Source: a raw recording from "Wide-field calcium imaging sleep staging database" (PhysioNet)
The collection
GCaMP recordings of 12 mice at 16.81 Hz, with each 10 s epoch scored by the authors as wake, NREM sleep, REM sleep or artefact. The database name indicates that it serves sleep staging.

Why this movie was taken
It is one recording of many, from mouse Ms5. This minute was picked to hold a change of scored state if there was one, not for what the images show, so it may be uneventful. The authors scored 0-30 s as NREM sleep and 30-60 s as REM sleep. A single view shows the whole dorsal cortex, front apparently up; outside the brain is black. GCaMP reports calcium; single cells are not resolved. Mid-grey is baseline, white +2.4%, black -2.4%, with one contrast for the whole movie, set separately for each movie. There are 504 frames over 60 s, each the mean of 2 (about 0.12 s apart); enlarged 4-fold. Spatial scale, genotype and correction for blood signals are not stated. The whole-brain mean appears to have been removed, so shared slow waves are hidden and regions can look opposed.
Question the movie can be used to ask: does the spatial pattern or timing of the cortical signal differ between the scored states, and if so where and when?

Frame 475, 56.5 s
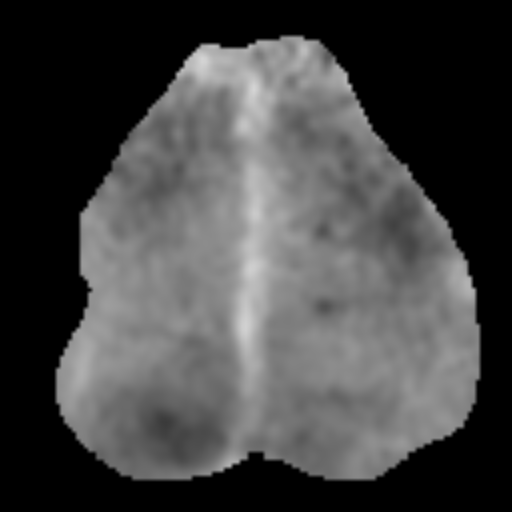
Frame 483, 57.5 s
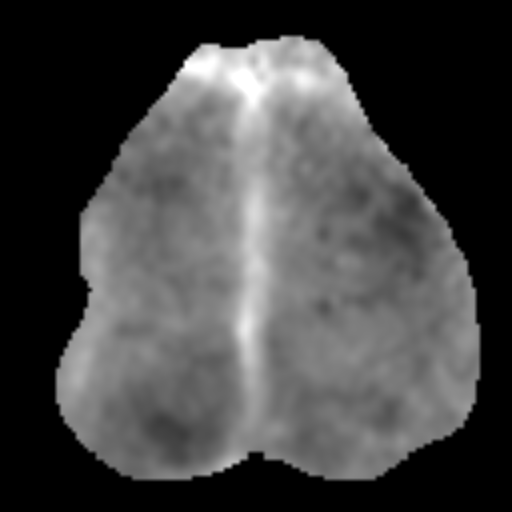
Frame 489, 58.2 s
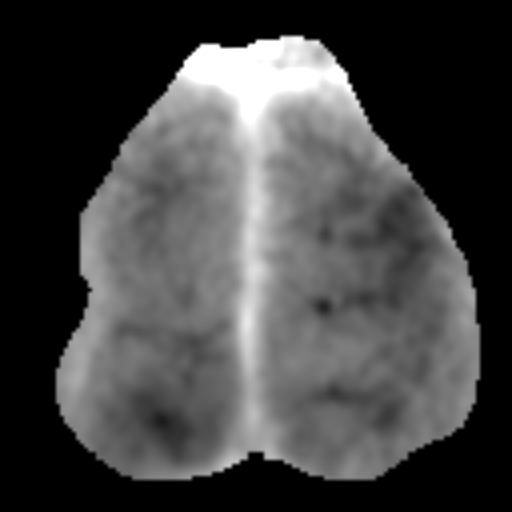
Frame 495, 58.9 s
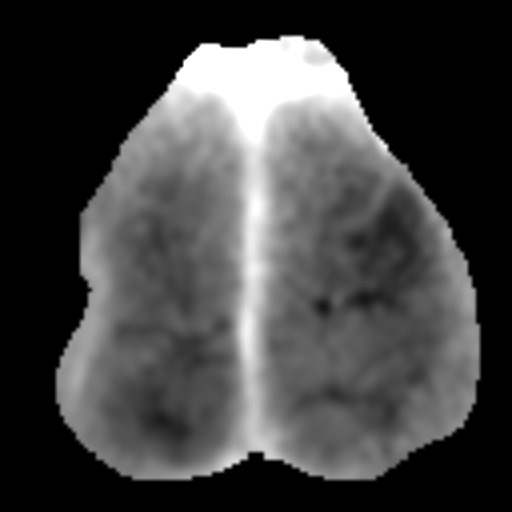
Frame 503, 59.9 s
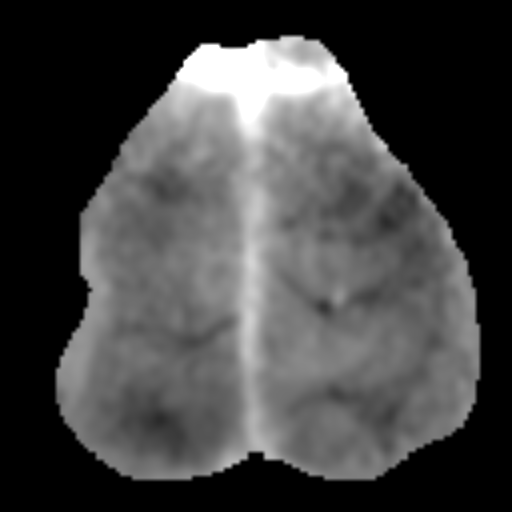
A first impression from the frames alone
Two vascular compartments take opposite signs in the late-REM surge. From 56.3 s the sinus and frontal T brighten, while fine branching lines in parietal and visual cortex darken and part of the lateral rim looks bright. Simple loss of blood from all vessels should not brighten large veins and darken small ones. Inference: a brain-wide fluorescence fall from rising cortical blood volume, hidden by mean removal, would leave the sinus and rim (which share it least) relatively bright and small dilating vessels darkest. Movement or a real shift of blood between compartments could also do this. If the first reading holds, the brightest event in the movie is an inverted image of a global fall.

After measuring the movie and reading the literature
Bright brain vein in REM may mirror cortex
At the end of one REM episode in one mouse the large midline vein brightens while some finer surface vessels darken, but this looks like two overlaid signals (probably an inverted copy of a cortex-wide dimming made by the processing, plus a slower trace of blood change) rather than two kinds of vessel behaving oppositely.

What cannot be tested comes first. The brain-wide mean was removed and cannot be restored, and there is no reflectance, diameter, EMG or GFP control. Whether cortical fluorescence fell, and why, is therefore inference.

In the last four seconds of this REM minute the superior sagittal sinus and a frontal T brighten while some thin posterior lines darken. This is one event in one mouse. Sinus contrast against its own flanks, which subtracting a mean cannot alter, climbs from about 0.4 to 1.7%, peak 2.2%. Thin lines lose about 0.3% and repeat between alternate frames. A smaller event at 32 s looks alike. The rim hardly rises.

Two vascular compartments with fixed opposite signs do not hold up. In 6 of 6 of the largest late steps, sinus and T move together against bilateral cortex, reversing within 0.12 s. In those steps 4 of 4 vessel segments, outlined from two other recordings of this mouse, follow the sinus (r 0.77; 0.78 far from it; no shifted mask of 748 as high). Over seconds, 2 of 4 segments darken and 2 brighten; the whole set is not beyond chance placement (p 0.31), and its slow correlation of -0.95 is matched by 7 of 33 earlier windows. Slow opposition appears in 0 of 2 same-mouse recordings.

I infer that structures with little indicator show the removed cortical mean upside down, since blood volume does not change in 0.12 s. A simple mirror model fits sinus and cortex but not the rim. Against it, vessels follow the sinus only weakly before 55 s, where the late-event mask goes the other way, and frame-to-frame midline opposition holds in 5 of 6 movies, failing in Ms2. The slow darkening may be blood left by imperfect correction, in keeping with high REM blood volume and phasic surges in rats.

Processing could have made much of this: mean removal inverts low-signal structures, averaging of pairs limits timing to 0.12 s, clipping hides the T peak, and a minute ending at 60 s cuts the event off. A plain sideways shift is unlikely; depth change is not excluded.

The nearest paper opened is PMC7758068. The source paper was not found. What is left as new is a change of vessel sign with time scale, in one event. The first reader was partly right about inversion; unsubtracted fluorescence with reflectance would decide.

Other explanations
1. One brain-wide fall from rising blood volume, inverted by mean removal (first reader). For: slow course, darkest posterior vessels. Against: fast reversing steps in which 4 of 4 segments follow the sinus, and 2 of 4 segments brighten slowly. About 0.15 as sole cause.
2. Sinus and T truly brighten (blood, oxygenation or overcorrection) and cortex falls partly through subtraction. For: T is clipped above the sinus; rim does not fit the mirror model. Against: patchy cortical fall. About 0.15.
3. Movement, breathing or focus. For: onset at 32 s within about 0.5 s; fast late steps near 1 Hz; one bright-dark vessel spot. Against: single-peaked sinus, lateral rims of the same sign, left-right antisymmetric energy only 0.05-0.13. These tests exclude a plain sideways shift, not depth or focus change. About 0.13.
4. Real shift of blood between two compartments. Against: the sign relation changes with time scale and is positive in 2 of 2 same-mouse movies. About 0.02.

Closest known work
Nearest: PMC7758068 (passages opened): mouse blood volume and arteriole diameter rise in REM and fall within seconds of waking. Same: vascular direction and time scale. Differs: no GCaMP mean removal, no sinus-versus-vessel sign.
PMC9705305 (passages opened): rat functional ultrasound, phasic vascular surges in REM. Same: cortical surges lasting seconds. Differs: species, method.
PMC12119086 (passages opened): GFP fluorescence changes from vessel occlusion; suspects that sinus and local vessel diameters are less well correlated in ACC. Differs: no REM, no mirror effect.
PMC5648115 (passages opened): WashU GCaMP protocol, ratiometric correction and global signal regression. Differs: not shown to be this dataset's pipeline.
PMC9653484 (passages opened): REM cortical calcium; global signal regressed, large vessels masked out.
PMC4923135 (search result only): global regression can introduce spurious negative correlations in fMRI.
Left as new: only the change of vessel sign with time scale, in one event.

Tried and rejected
First automatic vessel mask: picked up the right parietal activity patch, no stable relation with the sinus (r -0.05); replaced by hand boxes, then a mask from fc6 and fc8, which was chosen for following the sinus there, so fc6 and fc8 are not independent tests of it.
Fixed opposite sign of sinus and vessels: rejected; right boxes were mostly positive in fc6 and fc8, one near zero.
Slow r -0.95 as evidence special to the event: withdrawn (7 of 33 earlier windows). Whole-mask slow darkening: not significant (p 0.31).
Vessel following as a constant property of this movie: withdrawn (weak before 55 s).
Duplicate frames: rejected. Restoring the mean: impossible; it stays near 126.6 until clipping.
Sideways shift: not supported.

